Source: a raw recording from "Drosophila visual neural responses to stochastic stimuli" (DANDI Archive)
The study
The authors alter ion channel expression in single neuron types of the Drosophila motion-detection circuit and ask how the timing of excitatory and inhibitory inputs relates to the speed tuning of motion detection. Direction-selective T4 cells (light edges) receive excitation from Mi1 and Tm3 and inhibition from Mi4 and CT1.

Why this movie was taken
It is one of many recordings of neural responses to visual stimuli, here from a female control fly with no manipulation listed (Mi1_GC6f); other files show flies with altered channels in Mi1. Mi1 neurons in the optic lobe of a living fly express GCaMP6f (brighter when calcium rises), imaged by two-photon microscopy at 930 nm. One greyscale panel; no structure is labelled. The clip is an excerpt of raw frames 8689-9468 of 11577, four averaged per movie frame (about 0.31 s), 0 to 59.69 s from the clip's start, assuming 13 Hz (one header says 3 Hz). Averaging blurs fast signals. Frames appear already motion-corrected, so jumps or black margins may occur; stripes or uniform flicker are probably stray stimulus light. Light smoothing, fixed contrast, no bleaching correction; scale unknown. Stimulus type and times within the clip are not stored.

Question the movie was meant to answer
How does calcium in Mi1 neurons of a control fly vary over time during a visual stimulus session?

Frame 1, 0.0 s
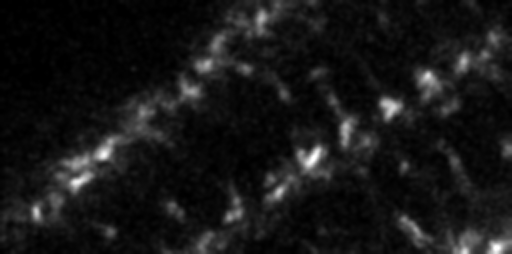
Mi1 is a columnar interneuron of the fly's medulla, with roughly one cell for each point in visual space. Known anatomy places its arbors in layers M1, M5 and M9-10. Lamina neuron L1 drives it in M1 and M5: light reduces L1's inhibitory glutamate release, so Mi1 depolarizes, calcium enters and, in M10, it releases acetylcholine onto T4 dendrites. There its excitation joins that of Tm3 and meets inhibition from Mi4 and CT1, whose relative timing helps set T4's direction and speed tuning. This control fly provides the unmanipulated Mi1 calcium time course.

Here the Mi1 arbors form two oblique bands of repeating bright clusters, with part of a probable third at the lower edge, and thin neurites cross the gaps between them. The middle band is probably M5, where compact, lobed arbors recur at intervals suggesting neighbouring columns; the outer bands are probably M1 and M9-10, but their order cannot be settled without labels.

GCaMP6f is already visible in many arbors and strongest in a few, including a V-shaped one in the middle band. One frame cannot separate high calcium from more indicator or better focus, so this is only a starting point: any activity must show as change within the same arbor.

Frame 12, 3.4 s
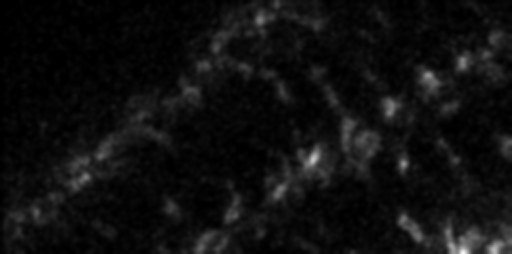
Mi1 calcium probably falls at the end of this interval, after about three seconds of fluctuation without a lasting change. The arbors of the upper outer band wax and wane, reach a brief high at 2.5 s, then lose about 60% of their GCaMP6f signal by 3.4 s. Compact middle-band arbors fall over the same second and almost as far, by about half, so the drop is shared by many columns in both bands; the ring-shaped arbor dims less and ends near its starting level. Bleaching would be more gradual.

A darkening stimulus could do this: L1 would release more glutamate and inhibit Mi1 through GluClα, with GABA acting through Rdl channels known to contribute [PMC6845231]. Calcium would then be cleared and drive to T4 would weaken. Fine neurites sharpen and fade between moments, suggesting small shifts in focal depth, which could explain why some arbors dim less but not easily so wide a drop. Without stimulus timing, a calcium decrease is only the likelier reading; recovery in the same arbors, at matching focus, would support it.

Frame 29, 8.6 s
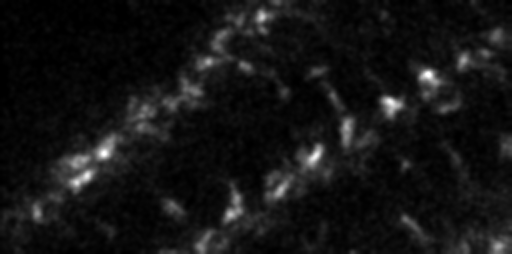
Mi1 calcium probably stays low for about four seconds, then rises across many columns at once. Both the upper outer and middle bands dim further by 4.3 s, with partial, uneven recoveries before the weakest point near 6.8 s. Between 7.7 and 8.6 s, GCaMP6f signal climbs sharply in the same arbors of both bands and in neurites between them, while the dark surroundings barely change, arguing against stray stimulus light. This recovery also rules out bleaching as the main cause of the earlier fall.

A brightening shared by these columns would fit: L1 would release less glutamate, relieving Mi1 of GluClα inhibition so that it depolarizes and calcium enters, which should strengthen excitation of T4. Focus still contributes, though: the ring-shaped arbor and the lower-edge clusters remain weaker than at 3.4 s, and some arbors change outline. Response size therefore cannot be compared between layers, and a visual trigger remains a guess.

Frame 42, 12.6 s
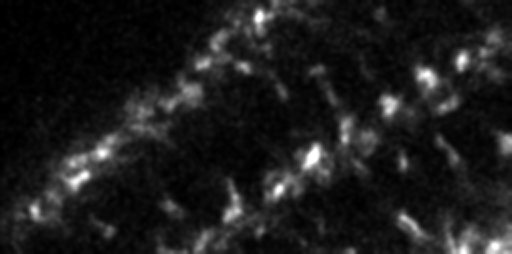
Mi1 calcium probably stays raised after 8.6 s, sags by about a third to 11.4 s, then climbs across columns to a peak at 12.6 s. The sag is no return to the earlier low: at 11.4 s the upper outer band still has about twice its 6.8 s signal. Both main bands weaken unevenly from about 9.2 s. GCaMP6f usually decays within a few hundred milliseconds, so the indicator alone would not explain this slow decline; fading excitation could. The best evidence for calcium entry comes between 11.4 and 12.0 s, when the V-shaped arbor brightens by about three quarters while keeping nearly the same outline; its neighbours and the upper band follow. Continued L1 disinhibition could keep these columns depolarized, but a visual trigger remains unproven.

Focus still confounds the dip. Lower-edge clusters and nearby neurites sharpen and brighten around 10.5-11.4 s, while the other bands dim, as expected if the plane shifted depth, though layer-specific activity is possible. The rod-like middle-band arbor fades and then regains its 8.6 s shape by 12.6 s, so part of the earlier rise may also have been refocusing.

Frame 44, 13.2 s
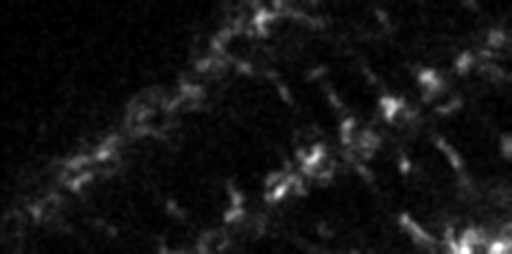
Mi1 calcium probably falls within about 0.6 s, most clearly in the upper outer band, ending the high phase that began near 8 s. Its paired clusters dim by 12.9 s and more by 13.2 s, to about half, while largely keeping their outlines, which favours falling calcium over loss of focus. This speed fits GCaMP6f decay once calcium entry drops and pumps clear the cytosol, unlike the slow decline after 9 s. Waning L1 disinhibition, whether from darkening or from a response that fades under steady light, could stop that entry; neither can be confirmed here.

The middle band dims less evenly: its rod-like arbor weakens and looks more lobed, but the triangular arbor nearly holds its signal. Lower-edge clusters stay bright and several neurites remain distinct or sharpen. This resembles the pattern around 10.5-11.4 s, so a recurring depth shift probably contributes, and the difference between bands does not establish layer-specific calcium.

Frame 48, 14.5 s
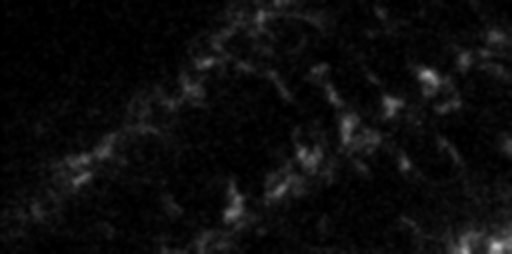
Mi1 calcium probably keeps falling, and the decline now reaches the middle band as well as the upper outer band. Most compact middle-band arbors lose much of their GCaMP6f signal between 13.2 and 13.8 s, slightly after the upper band's drop, so the uneven dimming at 13.2 s looks less like a lasting layer difference. At 13.8 s thin neurites are crisp while arbors beside them are dim and keep roughly their shapes, which favours calcium clearance over simple defocus. L1 inhibition returning in darkness, or a response fading under steady light, would both reduce calcium entry and should weaken excitation of T4.

The later part is less secure. A few arbors brighten at 14.2 s and mostly dim again by 14.5 s, too briefly and locally to count as a new response. The neurite beside the lower-edge clusters loses most of its signal, but it did so in the low after 3.4 s too, so it may be losing calcium with the arbors. Another neurite, joining an upright middle-band arbor, strengthens meanwhile, which suggests that the focal plane also shifted.

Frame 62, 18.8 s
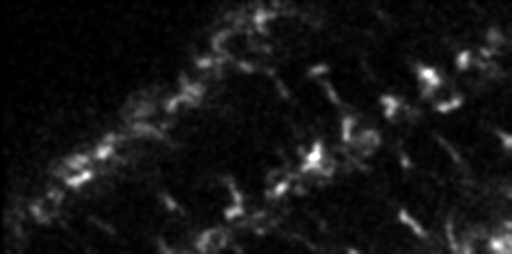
Mi1 calcium probably rises again, after lingering low until about 17.2 s. Small, patchy brightenings between 15.1 and 16.3 s fade, and both main bands reach their weakest near 16.9 s. Between 17.2 and 18.2 s, GCaMP6f signal climbs in the upper outer band and in several middle-band arbors, including the rod-like one, while most outlines change little. That favours calcium entry across many columns, as renewed L1 disinhibition would produce, and it should strengthen excitation of T4. The signal slips at 18.5 s, then reaches a new high at 18.8 s. This rise comes about ten seconds after the one near 8 s, and the falls near 3 and 13 s are spaced alike, which hints at a repeating drive, though two cycles without stimulus timing cannot show one.

The last step, to 18.8 s, is less clean: neurites toward the lower edge also sharpen and the ring-shaped arbor regains its rim, so better focus probably adds to the peak. Lower-edge clusters follow the other bands only loosely: they stay brighter through the low, dim with them at 16.6-16.9 s and brighten again at 17.8 s.

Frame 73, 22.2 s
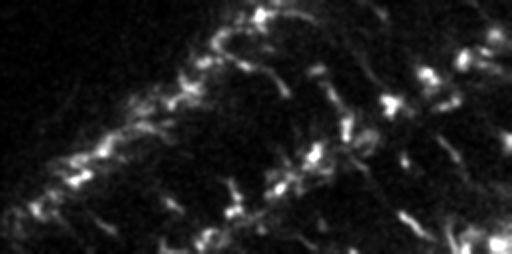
Mi1 calcium probably stays in a raised state after 18.8 s, dips briefly, then climbs in steps to a broad high at 22.2 s. By 19.4 s GCaMP6f signal has fallen in all three bands, though the upper outer band keeps about twice its 16.9 s level. The V-shaped arbor shows a second arm and the rod-like arbor blurs, so movement out of the plane probably deepens this dip. Recovery is strong by 20.0 s, slips at 20.3 s, then builds steadily from 20.6 s.

The rise from 21.5 to 22.2 s is clearest in the rod-like arbor and the triangular one, which brighten within similar outlines. The lower-edge clusters rise with the other bands, which favours shared calcium entry, perhaps through L1 disinhibition, and should strengthen excitation of T4. Sharper neurites suggest that focus also improves, and the V-shaped arbor gains little.

A climb lasting more than two seconds is unlike the usual Mi1 response to a step of light, which peaks and then decays to a plateau within about 2 s [PMC6845231]. Flickering or changing light could sustain such a climb, but that is a guess.

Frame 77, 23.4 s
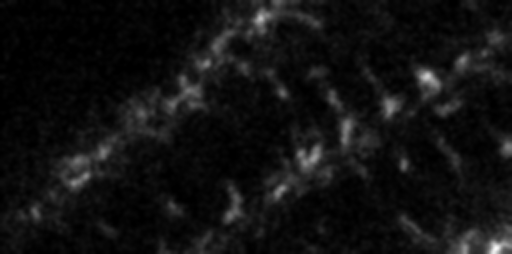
Mi1 calcium probably falls in two phases, a modest decline after 22.2 s and then a steep drop across columns in the last 0.3 s. Signal weakens at 22.5 s, but arbors and neurites blur as well, so movement explains part of that step. The better evidence comes at 23.1 s: neurites are crisp again, yet the rod-like arbor and the triangular one beyond it remain dimmer than at 22.2 s within similar outlines, as expected if calcium is being cleared.

By 23.4 s all three bands have lost GCaMP6f signal together. Such a fast drop is plausible if calcium entry stops, perhaps as L1 inhibition returns or a response fades, and would weaken excitation of T4. Fine neurites fade as well, however, and the compact arbor beside the rod-like one had already begun to show a second arm by 22.8-23.1 s. A shift in depth, similar to that suspected at 19.4 s, therefore probably exaggerates the loss.

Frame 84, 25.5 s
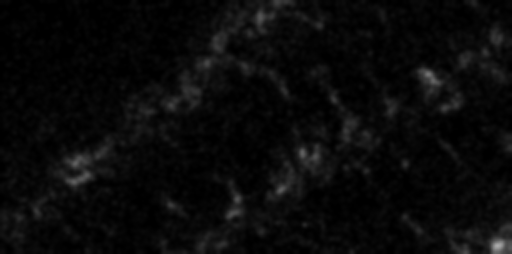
Mi1 calcium probably keeps falling for another two seconds, so the drop at 23.4 s was the start of a longer decline and not just a brief loss of focus. At 23.7 s fine neurites sharpen again without the arbors regaining their GCaMP6f signal. The largest step comes by 24.6 s, when the rod-like and triangular arbors are much dimmer although the neurite leading to the rod remains distinct. After uneven holding at 24.9-25.2 s, both weaken further by 25.5 s, while the curved neurite below the upper outer band stays clear.

GCaMP6f decay alone should be faster than this, so calcium entry is probably tapering as L1 inhibition returns or a response fades, with weaker excitation of T4 expected. The loss is uneven: the paired clusters of the upper outer band hold up relatively well. The compact arbor beside the rod changes from one bright lobe to two, so shifting depth still contributes, and column differences remain uncertain.

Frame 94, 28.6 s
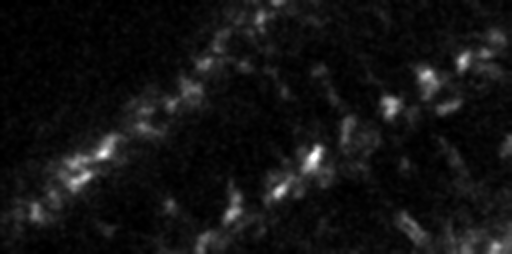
Mi1 calcium probably recovers in two steps, a modest rise by 26.5 s and a larger one across columns between 28.0 and 28.6 s, separated by a dip. In the first, GCaMP6f signal climbs in both main bands; the middle band holds to 27.1 s while the upper outer band is already fading, and both are weaker at 27.7 s.

The second step is the stronger evidence for calcium entry: the triangular arbor, nearly silent in the first, brightens about fourfold, the paired clusters of the upper band more than double, and the rod-like arbor nearly doubles, all in similar positions. Renewed L1 disinhibition could depolarize these columns together and strengthen excitation of T4. The step comes about ten seconds after the rise near 18 s, as a repeating drive would, though no stimulus timing confirms it. The curved neurite below the upper band brightens modestly too, so it cannot be used to exclude better focus.

Depth still shifts. The V-shaped arbor beside the rod goes from two lobes to one, briefly shows two again at 28.0-28.3 s, then becomes one bright lobe, so its gain may be partly refocusing. The lower-edge cluster stays slightly below its 26.8 s level, so layer differences remain unresolved.

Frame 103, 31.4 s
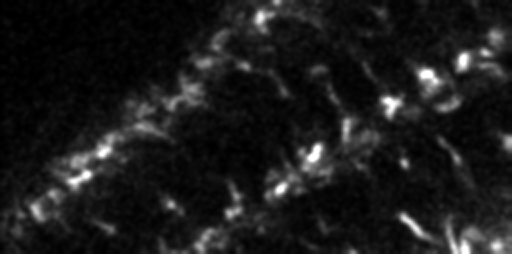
Mi1 calcium probably stays high after the 28.6 s rise and climbs further, with a small dip at 30.2 s, so that by 31.4 s the upper outer band is nearly half as bright again as at 28.6 s. Between 28.9 and 29.5 s both main bands simply hold. The 30.2 s dip is insecure, because arbors and neurites blur together, and the sharp regain at 30.5 s is largely refocusing.

The cleaner sign of calcium entry comes at 30.8 s: compact arbors beside the ring-shaped one brighten and the paired clusters of the upper band stay bright, even though neurites soften again. Sustained or renewed L1 disinhibition could hold these columns depolarized and keep exciting T4. This slow climb again differs from the peak-and-plateau response of Mi1 to a plain step of light [PMC6845231], so a changing stimulus is possible.

By 31.4 s those middle-band arbors are brighter still, but the upper band gains little after 30.8 s. Crisp neurites and a clearer ring rim show that better focus adds to this peak, so its height is not a pure calcium measure.

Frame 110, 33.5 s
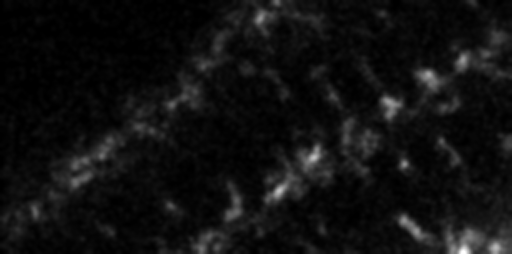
Mi1 calcium probably stays high until about 32.0 s, tapers slightly to 32.9 s, then falls steeply across columns by 33.5 s. The upper outer band leads by about one frame: its paired clusters dim clearly at 33.2 s and lose about half of their 32.9 s GCaMP6f signal by 33.5 s, while their positions and outlines stay recognisable, which favours calcium clearance over simple defocus. Several compact middle-band arbors are still bright at 33.2 s and drop only in the last step. Returning L1 inhibition, or a response fading under steady light, could close off calcium entry this quickly and would weaken excitation of T4. The fall comes about ten seconds after the one near 23.3 s, which itself followed the 13 s fall by ten seconds.

The upper band also dimmed before the middle band at 13.2-13.8 s, but at 3.1 and 23.4 s the two fell together, so the order is not a fixed property of the layers. Depth confounds it as well: the curved neurite below the upper band fades with the arbors, while the lower-edge clusters stay comparatively bright, as in the earlier suspected shifts. The fall itself is therefore firmer than its sequence.

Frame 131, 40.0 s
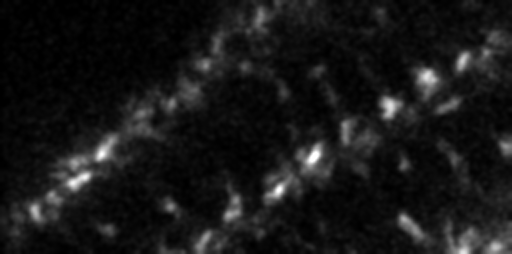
Mi1 calcium probably stays low in the upper outer band for nearly five seconds after the fall at 33.5 s, while some middle-band arbors stay raised for most of that time. The upper band holds at about 40% of its 31.7 s peak and is weakest near 36.6 s. In contrast, the arbor on the far side of the V-shaped one from the rod fluctuates but regains nearly its full GCaMP6f signal as late as 36.0 s, and the lower-edge clusters fade only slowly. Both patterns outlast GCaMP6f decay, so calcium entry may have differed between columns or layers, but a plane better placed for those arbors would look the same.

Recovery starts near 38 s: the V-shaped arbor doubles between 37.5 and 38.5 s and the paired clusters nearly double. Signal slips by 39.1 s, then rises across columns to 40.0 s, with the triangular arbor joining. The onset falls about ten seconds after the rise near 28 s. Renewed L1 disinhibition could depolarize these columns together and should strengthen excitation of T4.

The V-shaped arbor alternates between one lobe and two during this rise, so tissue still moves, but its shape does not simply follow the signal.

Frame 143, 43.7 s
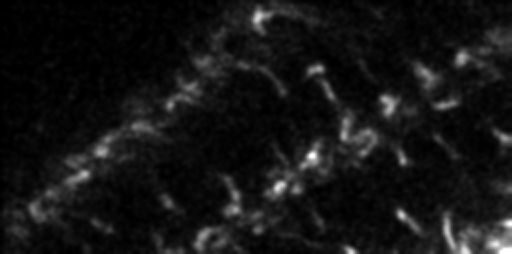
Mi1 calcium probably stays raised after 40.0 s, with a dip at 40.6-41.5 s, until about 42.2 s, then drops across columns by 42.5 s. Some structures blur during the dip, so movement may deepen it. By 42.2 s the middle-band arbors have regained nearly their 40.0 s GCaMP6f signal and the lower-edge clusters exceed it, so the high phase had not ended. The drop is quick: in about 0.3 s the upper outer band loses some 30% and the middle band nearly 40%. It comes nine to ten seconds after the fall at 33.2 s. Returning L1 inhibition or a fading response would fit, with weaker excitation of T4 expected.

The fall is incomplete and the arbors then diverge. The paired clusters and the triangular arbor stay well below their 42.2 s level, whereas the ring, the rod, its attached neurite and the lower-edge clusters brighten by 43.4-43.7 s. Because neurites and the ring's rim are crisp at 43.7 s, that second brightening is probably mostly refocusing, though activity limited to some columns remains possible. The V-shaped arbor shows two lobes at 41.2 and 42.5 s but one at 41.8 and 43.1 s, so depth keeps shifting.

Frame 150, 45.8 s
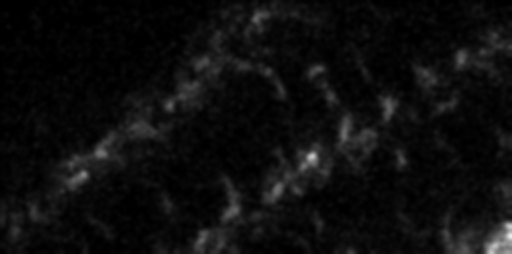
Mi1 calcium probably holds until about 44.9 s in the arbors that were still bright, then falls by 45.8 s, completing the decline that began in other columns at 42.5 s. The ring loses its crisp rim by 44.0 s while compact arbors next to it stay bright or gain slightly, which supports the earlier reading that its peak at 43.7 s was mostly refocusing. The arbor beyond the triangular one, away from the rod, fades steadily throughout, so the columns do not fall together this time.

The best evidence for calcium clearance comes at 45.2 s: the compact middle-band arbors and parts of the upper outer band have lost GCaMP6f signal, yet the upright arbor's neurite and the curved neurite below the upper band remain distinct. Returning L1 inhibition or a fading response could reduce calcium entry this way and would weaken excitation of T4.

The deeper loss at 45.5-45.8 s is less pure. Arbors blur and change outline, and neurites near the lower edge nearly vanish while the cluster there stays bright, so a depth shift probably exaggerates it. Still, the curved neurite is clear again at 45.8 s without recovery of the arbors, so some of the drop is probably real.

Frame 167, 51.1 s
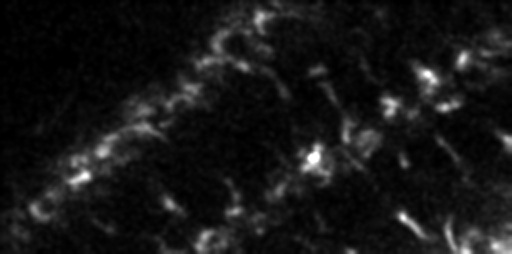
Mi1 calcium probably stays low until about 48.6 s apart from a single flash, recovers unevenly from about 49.2 s, then rises across many columns by 51.1 s. The upper outer band is faint at 47.7-48.0 s, too long after the fall for lingering GCaMP6f decay alone, so calcium entry probably stayed reduced. At 48.3 s both main bands and above all the V-shaped arbor brighten for one frame, about ten seconds after the rise near 38 s; this may be a weak response at the expected time, or a moment of better focus. The sustained rise starts about a second later in the paired clusters. By 50.2 s compact arbors beyond the ring brighten in nearly the same shapes while the curved neurite nearest them fades, which favours calcium entry over general refocusing. Most of the upper band joins in the last step, as shared L1 disinhibition could produce, and excitation of T4 should strengthen.

That peak is partly optical: neurites near the lower edge and the ring's rim sharpen. The arbor on the far side of the V-shaped one from the rod peaks briefly near 46.8 s and stays dim at the end, while the rod regains its signal and the V-shaped arbor is very bright, so comparison between columns or layers is limited.

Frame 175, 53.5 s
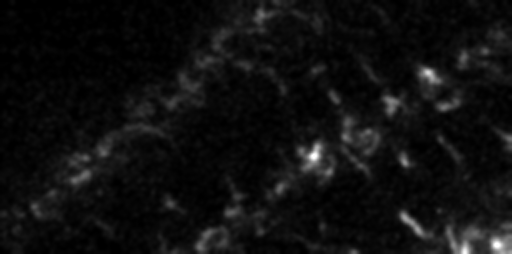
Mi1 calcium probably stays high, with a dip at 51.7 s, until about 52.9 s, then falls quickly by 53.5 s, most in the upper outer band. Its paired clusters regain their signal at 52.6 s, dim by 53.2 s and lose more than half of it by 53.5 s. They keep their outlines and the curved neurite below stays visible, favouring calcium clearance over defocus. Returning L1 inhibition or a fading response would fit, with weaker excitation of T4 expected.

Middle-band arbors fall over the same frames but somewhat less. The V-shaped arbor splits into lobes while the ring's rim and lower-edge clusters stay clear, so a depth shift probably contributes, and a true layer difference remains unproven.

This fall extends a regular series: the upper band drops near 3.0, 13.3, 23.3, 33.2, 42.4 and 53.4 s, and begins to rise near 8, 18, 28 and 38 s, alternating about five seconds high and five low; the rise after 48 s was late. Such clock-like timing fits a repeating stimulus better than spontaneous activity. Sideways movement and overall image sharpness show no matching rhythm, so movement is a poor explanation for the cycle itself, although it distorts individual arbors.

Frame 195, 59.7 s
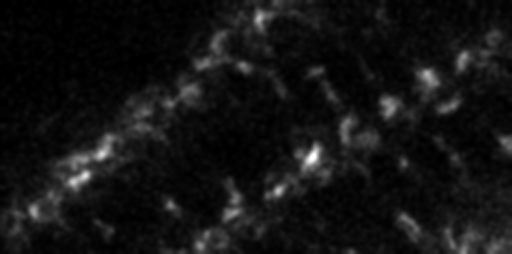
Mi1 calcium probably stays low from 54.5 to about 57.5 s in the upper outer band, then rises across columns in two steps, at 57.8-58.2 s and again at 59.4-59.7 s. All three bands have lost GCaMP6f signal by 54.5 s. A few middle-band arbors begin to brighten at 57.2 s, but the shared rise comes between 57.5 and 58.2 s, when the paired clusters nearly double and the V-shaped arbor more than doubles in nearly the same positions. That speed and spread fit renewed calcium entry through L1 disinhibition, with excitation of T4 expected to strengthen. The signal then slips until 59.1 s before climbing back by 59.7 s, most clearly in the paired clusters.

The curved neurite below the upper band brightens with the first step and fades from 58.8 s, so focus probably contributes to both the rise and the dip. The V-shaped arbor changes from one lobe to two at 58.8-59.1 s and back by the end, and the lower-edge clusters stay well below their 53.5 s level, so responses still cannot be compared between bands.

The onset near 57.8 s is about ten seconds after the weak flash at 48.3 s and twenty after the rise near 38 s, which continues the cycle. Its length in seconds depends on the assumed 13 Hz, and the stimulus remains unknown.

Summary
Mi1 relays light-increment signals through the medulla. Light reduces L1's glutamate release and so relieves inhibition of Mi1, which depolarizes, gains calcium and releases acetylcholine onto T4 alongside Tm3, while Mi4 and CT1 inhibit T4. GluClα is required for this response across the visual system, but losing it from Mi1 alone spares the response, and GABA acting through Rdl channels also contributes [PMC6845231].

Here Mi1 arbors in probably three layers alternated between high and low GCaMP6f signal, mostly together across columns and with a period of about ten seconds. The upper outer band fell near 3.0, 13.3, 23.3, 33.2, 42.4 and 53.4 s, and rose near 8, 18, 28, 38 and 57.8 s; after 48 s it showed only a brief flash and recovered from about 49 s. High phases lasted about five seconds, often climbing to their end, as at 22.2 and 31.7 s. Most falls took 50-65% of the band's signal; the one at 42.4 s was weaker and uneven. The repeated recovery argues against bleaching as the main cause. Depth shifts altered many arbors, and T4 was not imaged.

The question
The movie answers this in good part. Mi1 calcium probably switches between high and low states about every five seconds, in many columns at once, with smaller fluctuations on top. The upper outer band shows this best: its paired clusters are bright at 0.0 s, dim at 6.8, 14.5, 25.5, 36.6, 47.7 and 56 s and bright again between. Sideways movement and overall sharpness show no such rhythm. Two other control recordings contain arbors with the same roughly ten-second alternation, clear in one and confined to a few arbors in the other, which points to a shared stimulus schedule more than to one fly's state or movement. What was shown is not stored, so the movie cannot say which feature of light drove the changes or how they relate to T4 tuning. Amplitudes, layer differences and fast kinetics cannot be measured reliably: at 43.7 s, crisp neurites and changed arbors show how much focus matters.

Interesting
1. The ten-second alternation probably follows a repeating visual stimulus. Confidence is high for the rhythm in this clip, moderate for a visual cause, and its length in seconds depends on the assumed 13 Hz. Aligning the traces with the stimulus log, and recording in darkness, would settle it.

2. The upper and middle bands fall within about a frame of each other, but the middle band often falls less, and from 33.5 to 36.3 s some of its arbors stay nearly fully bright while the upper band is low. Across the cycle the lower-edge clusters trail the upper band by roughly 0.8 s. Calcium clearance or synaptic input might differ between layers or columns. Confidence is low, because depth shifts could mimic this. Fast volumetric imaging of single labelled Mi1 cells, with a calcium-independent red marker, would test it.

3. The signal often keeps rising through a high phase (20.6-22.2 s, 28.6-31.7 s), whereas Mi1 calcium after a plain step of light peaks and decays to a plateau within about 2 s [PMC6845231]. A flickering or changing stimulus, or slow gain changes, could do this; both are guesses. Confidence is moderate for the climb, since focus adds to the peaks, and low for its cause. Comparing step, flicker and moving stimuli in the same cells would distinguish them.

